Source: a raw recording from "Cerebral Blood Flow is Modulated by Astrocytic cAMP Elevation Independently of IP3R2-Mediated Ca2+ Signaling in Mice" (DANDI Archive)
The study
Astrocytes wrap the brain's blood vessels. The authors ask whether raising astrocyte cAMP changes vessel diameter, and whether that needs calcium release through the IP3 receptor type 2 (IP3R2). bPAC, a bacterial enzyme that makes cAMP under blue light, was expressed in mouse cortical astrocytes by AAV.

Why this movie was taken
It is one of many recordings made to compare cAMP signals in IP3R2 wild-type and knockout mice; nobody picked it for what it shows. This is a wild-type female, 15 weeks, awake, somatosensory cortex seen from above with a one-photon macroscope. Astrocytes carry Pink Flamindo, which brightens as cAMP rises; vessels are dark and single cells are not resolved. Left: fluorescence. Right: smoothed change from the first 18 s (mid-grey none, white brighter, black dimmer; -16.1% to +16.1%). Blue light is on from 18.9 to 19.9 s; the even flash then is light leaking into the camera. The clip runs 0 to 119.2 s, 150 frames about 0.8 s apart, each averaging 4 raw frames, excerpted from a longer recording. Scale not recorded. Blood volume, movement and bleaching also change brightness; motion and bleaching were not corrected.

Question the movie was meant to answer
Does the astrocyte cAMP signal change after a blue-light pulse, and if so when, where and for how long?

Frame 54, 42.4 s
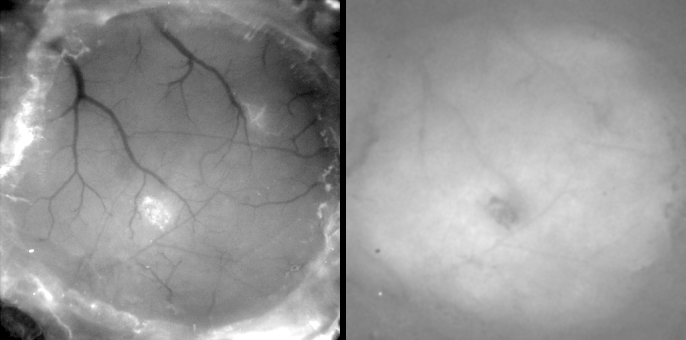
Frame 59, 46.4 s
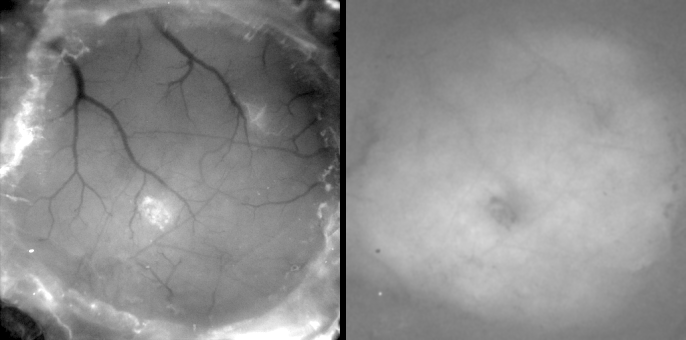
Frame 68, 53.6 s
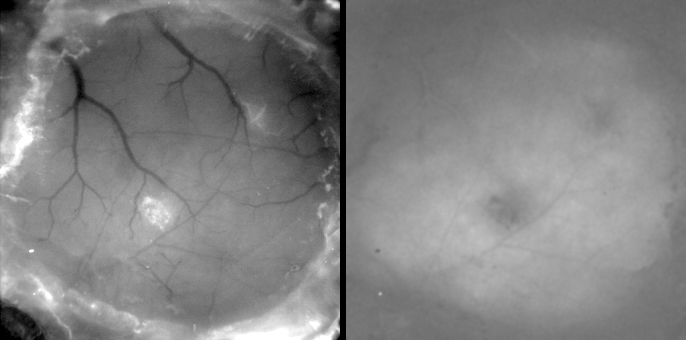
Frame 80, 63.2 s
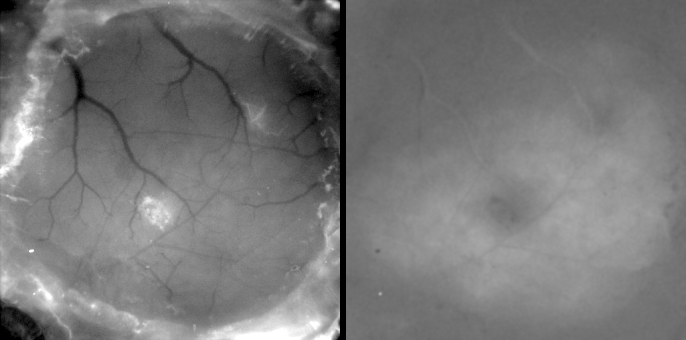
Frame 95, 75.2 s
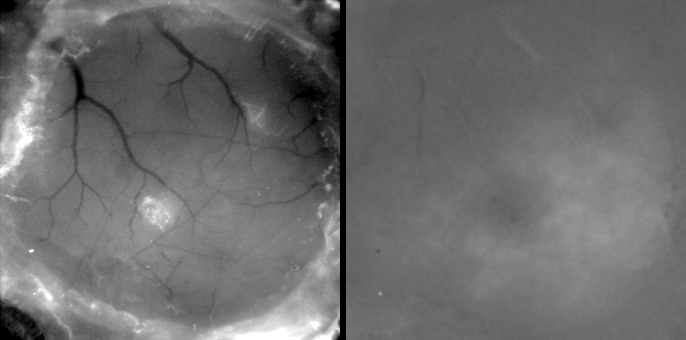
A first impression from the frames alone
A low-signal halo widens around the speckled spot during decay. At 20 to 24 s the deficit is largely confined to the spot, with a smooth shadow on the side toward the vessel end, and the tissue touching its other side is among the brightest. From about 54 to 78 s a diffuse darker zone surrounds the spot and spreads over tissue that had responded well. The smaller patch becomes conspicuous only from about 42 s, when the response is already falling. Dilution by steady autofluorescence predicts the greatest contrast at the peak and no widening, so it cannot be the whole cause. Astrocytes around a damaged or heavily transduced site may clear cAMP faster, for example through more phosphodiesterase in reactive cells. Faster bleaching, local hyperaemia or out-of-focus light from the spot are alternatives.

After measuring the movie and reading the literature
CAMP signal fades early around some bright spots
After a flash of light makes astrocytes produce the messenger cAMP, the sensor signal around one bright spot in a mouse's cortex peaks about as high as in nearby tissue but fades several seconds sooner, so a dark halo opens and widens; some other bright spots do the same and some do not.

The cause of this halo cannot be decided here: there was no dose series, phosphodiesterase block, histology, reflectance channel or movie without blue light. What can be decided is that the halo exists.

A one-second blue pulse raised the astrocyte cAMP signal across the window, which then decayed over about a minute. Tissue 20-30 px from the speckled spot's centre started slightly brighter than tissue at 45-60 px (+0.51% dF/F at 22-26 s). The sign reversed to -1.44% at 63-76 s and returned to -0.04% by the end, against a pre-pulse SD of 0.054. Normalised to their own peaks, the rings did not collapse: half-decay came at 53.3 s in the core, 55.6 s at 24-32 px and 60.5 s at 45-60 px, although the 24-32 px ring peaked no lower than outer tissue. The normalised deficit widened from about 25 to 45 px. The unsmoothed panel and a second baseline give the same answer.

The pattern is not general. A halo is clear at 2 of 5 distinct bright sites, one in each of two mice, each seen in two recordings. The smaller patch decays early inside but has no significant surround. A second bright patch in the second mouse shows nothing, and a knockout's bright zone stays within chance. A knockout without a bright spot has no such hole. Brightness alone therefore does not predict it.

A constant background cannot change a normalised decay. Bleaching fails because late levels and slopes match outer tissue, and shifts were at most 0.1 px. Local hyperaemia is unlikely but open: surface vessels near the spot behaved like distant ones, yet capillary volume was not measured. Blurred light from the core probably enlarges the zone, because halo and core share kinetics; the core must then itself decay early.

The likeliest reading is a shorter cAMP transient, graded around the spot. Faster clearance would do this. So would less light-made cAMP read by a compressive sensor, which shortens the response without lowering its peak; duration depended on light dose in cells with this sensor and enzyme. The data do not separate them. That the spots are injection sites is also a guess.

The nearest paper opened reports graded gliosis around AAV injections in mouse cortex. None found reports shortened cAMP responses around such a site, but the source paper itself could not be read. Graded blue pulses and a phosphodiesterase inhibitor would separate the two causes: if dose sets duration, a stronger pulse should prolong the halo's response; if clearance does, inhibition should remove the halo.

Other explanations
Dilution by steady fluorescence: explains the weak core (F0 7719 against about 6000); a constant cannot change a normalised decay. About 3% for the halo.

Bleaching: late level -4.96% at 24-32 px against -4.94% at 50-60 px; only the core is lower, -5.8%. Pre-pulse slopes -1.37 and -1.49 %/100 s. A one-way loss cannot open a halo and close it again. About 2%. Not tested in a movie without blue light.

Movement or focus: in-plane shifts at most 0.1 px; early decay in all four quadrants. About 2%; slow focus change not fully excluded.

Local blood-volume change: about 15%. Against: spontaneous fluctuations are shared by halo and far ring (gain 1.04, r 0.997), and surface-vessel contrast near the spot follows that of far vessels (main: near -3.95 to -3.86%, far -5.84 to -5.78% from 22-26 s to 63-76 s). For: the needed change, about -1.4%, is physiologically possible, all vessels do darken after the pulse, and capillary volume is not measured.

Out-of-focus light from the core: the halo trace fits 0.27 far + 0.93 core, so the two share kinetics and optical blur probably enlarges the zone. The core must itself decay early, so blur is not the sole cause. About 10% as main cause of the halo's extent.

Diffusional sink through coupled astrocytes: would widen; no direct evidence. About 3%.

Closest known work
Nearest: PMC10944330 (opened in passages). AAV8 in mouse cortex raises GFAP near injection sites in proportion to local expression. Same: a graded tissue change around an AAV site. Differs: neuronal promoter, histology, no cAMP. Left as new: a cAMP response of shorter duration, with undiminished peak, around some bright sites.

PMC5544736 (opened in passages): Pink Flamindo; in HeLa cells with bPAC, peak and duration depend on duration of blue light; Kd 7.2 uM. Same sensor and enzyme; no tissue map.

PMC8522238 (opened in passages): bPAC dark activity raises resting cAMP in some cells; no astrocytes or halo in passages read.

PMC5438188 (opened in passages): phosphodiesterase upregulation after brain injury, PDE4B2 in inflammatory cells; no astrocyte result in passages read.

PMC6981284 (opened in passages): Pink Flamindo in cortical astrocytes in vivo; no local decay map in passages read.

PMC12554215 (opened in passages): different photoactivated cyclase in cortical astrocytes; only reference-list hits.

PMC10701430 (not opened, opening of abstract only): A2A-driven cAMP in olfactory bulb astrocytes unaffected in EAE; weighs mildly against a general effect of inflammation.

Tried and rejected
Single common decay (the stated refuter): rings differ. Bleaching, in-plane movement, peak amplitude and shared fluctuations do not account for the speckled-spot halo. Display smoothing: the unsmoothed left panel gives the same contrasts. Baseline choice: two windows agree. Smooth spatial trend (R2 0.97): a hole remains, -0.086 at 20-30 px, but peak and F0 are extrapolated near the spot. Shift against stretch: inconclusive.

Results against the reading: no effect at the second bright patch in the second mouse; nothing beyond chance at the knockout's bright zone; smaller patch has no significant surround; one early width bin in the sister movie is out of order; the halo's kinetics are nearly those of the core, as blur would give. In the sister movie, smooth-model residuals at the patch stay negative out to 60 px, so that patch is not well isolated.

Projection, averaging and excerpting: 4-frame averaging (0.8 s) is short against differences of 5 s; the image is one plane seen by a macroscope, so depth and scattered light are mixed and could set the halo's extent; the clip's end at 119 s sets the baseline, but traces are flat by then. Scale unknown.

